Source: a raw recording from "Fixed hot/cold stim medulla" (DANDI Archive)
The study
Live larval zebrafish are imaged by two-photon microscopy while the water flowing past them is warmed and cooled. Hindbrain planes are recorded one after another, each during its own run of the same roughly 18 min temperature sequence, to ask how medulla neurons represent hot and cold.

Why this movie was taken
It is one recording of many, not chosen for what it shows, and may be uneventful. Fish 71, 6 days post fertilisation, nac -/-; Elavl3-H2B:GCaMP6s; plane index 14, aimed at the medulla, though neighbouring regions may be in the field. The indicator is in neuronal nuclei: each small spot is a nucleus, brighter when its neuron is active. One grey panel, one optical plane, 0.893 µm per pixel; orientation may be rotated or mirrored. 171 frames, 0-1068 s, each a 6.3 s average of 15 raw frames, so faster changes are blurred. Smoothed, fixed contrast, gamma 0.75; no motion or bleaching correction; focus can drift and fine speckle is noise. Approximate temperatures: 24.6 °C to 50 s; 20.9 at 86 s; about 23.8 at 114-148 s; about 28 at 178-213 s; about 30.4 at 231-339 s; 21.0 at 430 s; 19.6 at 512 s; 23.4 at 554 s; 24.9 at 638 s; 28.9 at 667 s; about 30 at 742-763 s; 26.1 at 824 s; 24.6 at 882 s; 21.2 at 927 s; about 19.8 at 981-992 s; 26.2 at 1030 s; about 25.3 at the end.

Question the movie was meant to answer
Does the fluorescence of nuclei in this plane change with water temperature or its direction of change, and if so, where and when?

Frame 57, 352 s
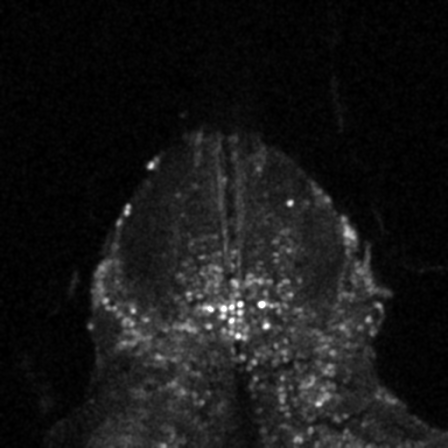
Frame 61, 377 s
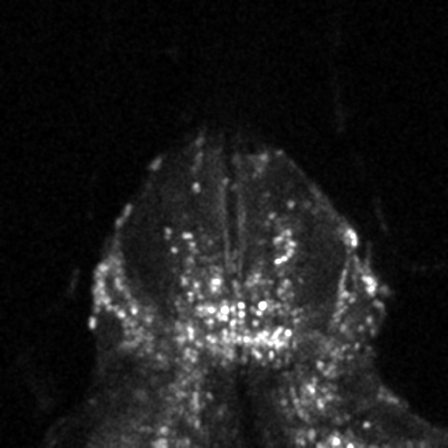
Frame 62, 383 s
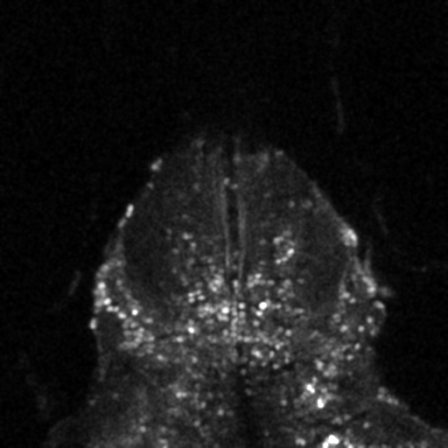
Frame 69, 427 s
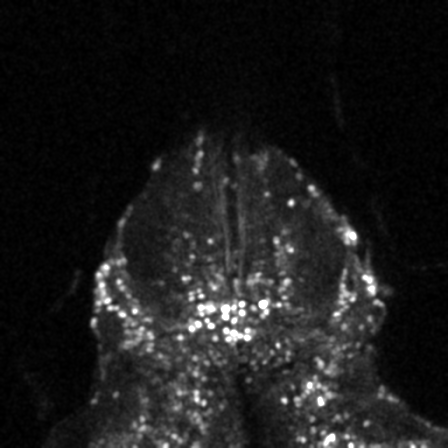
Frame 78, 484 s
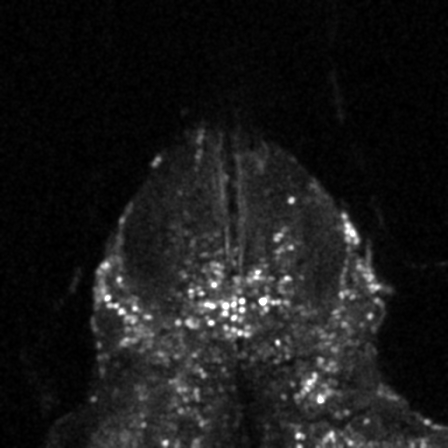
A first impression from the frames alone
Midline cluster enters a sustained active state in both long coolings, at very different temperatures. Seen: the nuclei are dim at 333 s and bright in the same places by 352 s (about 29 °C). They are strongest near 427 s and still bright at 484-515 s. In the second cycle they are dim at 911 s and bright at 942-974 s, having risen only near 22 °C. Slow cooling at 798-880 s gave only modest flicker, and the brief cooling to about 21 °C gave no plateau at 88 s. Inference: neither temperature level nor cooling rate alone explains this. A state switch that depends on thermal history or integrates cooling fits better. In mammals, medullary raphe neurons are cold-activated, so a midline cold-recruited population would be worth identifying, though this identity is speculative.

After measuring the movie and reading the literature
Midline hindbrain neurons switch on together during cooling
In one young zebrafish, a group of hindbrain neurons, mostly near the midline, that flicker together stayed bright during both long coolings, once from about 29 °C just after cooling began and once only from about 21.5 °C; why the two starts differ is untested.

Nothing here tests cause: there are two plateaus in one plane of one fish, no tail record, and no other opened movie contains these cells.

What is seen is a group of hindbrain nuclei, mostly near the midline, that flicker together at moderate temperature (17 cells; r 0.68 and 0.71 against 0.11 and 0.05 elsewhere) and are quiet near 30 °C. In both long coolings they become bright and stay so, for about 2.5 min and about 1 min.

The first reader's description holds. The box mean rises from about 0.24 at 332 s to 0.60 at 351 s, just after cooling begins and at about 29 °C, and the 17 cells average 0.82 to 505 s, with one dip at 383 s. In the second cycle, cooling from 30 to 25 °C leaves them at 0.2-0.3. A burst at 892-898 s, missed by the reader, collapses, and the plateau builds over several frames near 21.5 °C. Brief cooling gives flicker, then a short burst on rewarming, and no plateau.

Because these cells were chosen from the first plateau, I regrouped spots by flicker alone, excluding that period. A 30-spot ensemble emerged, 13 in the midline box; 17 of 30 rise at 351 s against 21 of 269 others, and 19 of 30 against 35 of 269 at the second entry. The coherent entry therefore survives, weaker and less confined to the midline than first claimed.

Could imaging have made it? Tissue position follows the rate of temperature change and the plane jumps between two focus states. Both entries fall inside one state, and focus-matched frames are dim for the first. The plateau ends coincide with focus jumps. Display saturation flattens plateau tops, and 6.3 s averaging hides bout structure and could make ramps look like steps.

The reader was right that level or rate alone fails. Integrated cooling fits the overall shape (R2 about 0.76), but every drop measure tested is smaller at 351 s than in the brief cooling that gave no plateau. I infer that spontaneous bouts become long-lasting as cooling raises excitability, so timing is partly chance. Against this, brightness is only weakly two-peaked and the second entry is gradual. A fast-cooling-from-hot trigger plus a separate cold trigger, or movement, remain open.

Cold activity itself is ordinary here: 106 of 318 spots in this plane follow both colds, and such cells recur in 3 of 5 other movies. The nearest opened paper, PMC10310322, reports slow cooling cells and complex medial hindbrain cells; only the synchronous ensemble and its differing entry temperatures are left as new. No paper for this dataset was located, and raphe identity is speculation.

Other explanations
1. Two triggers: fast cooling from a hot, adapted state (0.10 °C/s from 30.3 °C) and, separately, absolute cold. About 25%. For: each entry has a plausible trigger; slow cooling was only 0.067 °C/s. Against: two rules for two events; 21 °C at 86 s gave no plateau.
2. Thermal history or leaky cooling integral (first reader), about 15%. For: best overall fit (R2 about 0.76, against 0.55 for level and 0.06 for rate). Against: at 351 s the drop from a 20, 40, 60 or 120 s average is 0.73, 0.92, 0.73, 0.00 °C, while the brief cooling without plateau reached 1.2, 2.0, 2.4, 3.0; drop from recent maximum 1.4 against 3.7. More complex history models were not fitted.
3. Movement or arousal, about 15%. For: bursts at 100, 376 and 892-898 s recruit other cells and the first two coincide with image shifts; small shifts of about 0.6 px also occur at 339 and 345 s, just before entry 1. Against: few other cells step at 351 s (8%). No behaviour record.
4. Focus or drift artefact, under 5% for the entries, possible for the offsets. For: position follows temperature rate (r 0.87). Against: focus-matched frames are dim; most neighbours unchanged (26 of 34).
5. Caption temperatures are approximate; a lead of about 20 s would put the entries near 27 and 20.6 °C, still about 6 °C apart (inference).

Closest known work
Nearest, PMC10310322 (MINE, eLife 2023), opened at passages. Same: Elavl3-H2B:GCaMP6s larvae, temperature stimuli, slow cooling-responsive cells, complex thermosensory cells medially in rhombomeres 1-2, mixed thermal and swim cells in the superior raphe and interpeduncular nucleus. Differs: 22-30 °C random waves with behaviour; no synchronous plateau with differing entry temperature in the passages read. Left as new: only the synchronous flicker, and plateau entry at about 29 and about 21.5 °C, in one fish.
PMC13376501 (dorsal raphe, Nat Commun 2026), opened. Same: correlated raphe ensembles modulated by movement. Differs: juveniles; vibration, light and locomotion; no temperature in the passages read.
PMC4751628 (tph2 neurons), not opened, abstract only. Same: rostral raphe cells fire continuously in one condition (darkness). Differs: light, not cold.
PMC12151342 (thermal plaid, 2025), opened by word search: thermal coding in zebrafish; no matching passage found.
PMC10611468 (thermosensory thalamus review), opened at passages: background.
Mammalian cold and raphe papers, not opened: same idea of cold recruitment, different animal; identity here is unproven.

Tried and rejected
- Focus as cause of the plateau: rejected for entry 1 by matched frames, unlikely for entry 2; open for the offsets.
- Level, rate, leaky drop and drop-from-maximum: none gives entry at 351 s without entry at 56-96 s.
- All-or-none switching: not supported; weak histogram trough and a gradual second entry.
- Early entry as unique to the midline: rejected; 30 of 92 other cold-driven spots also reach half-response by 365 s (box 15 of 20).
- Cold response as unique to the midline: rejected; 106 of 318 spots in this plane follow both colds, shifted regressors give 0-1.
- Ensemble confined to the midline: rejected; 13 of 30 flicker-defined spots lie in the box.
- Registration failed once on a version error and was replaced.

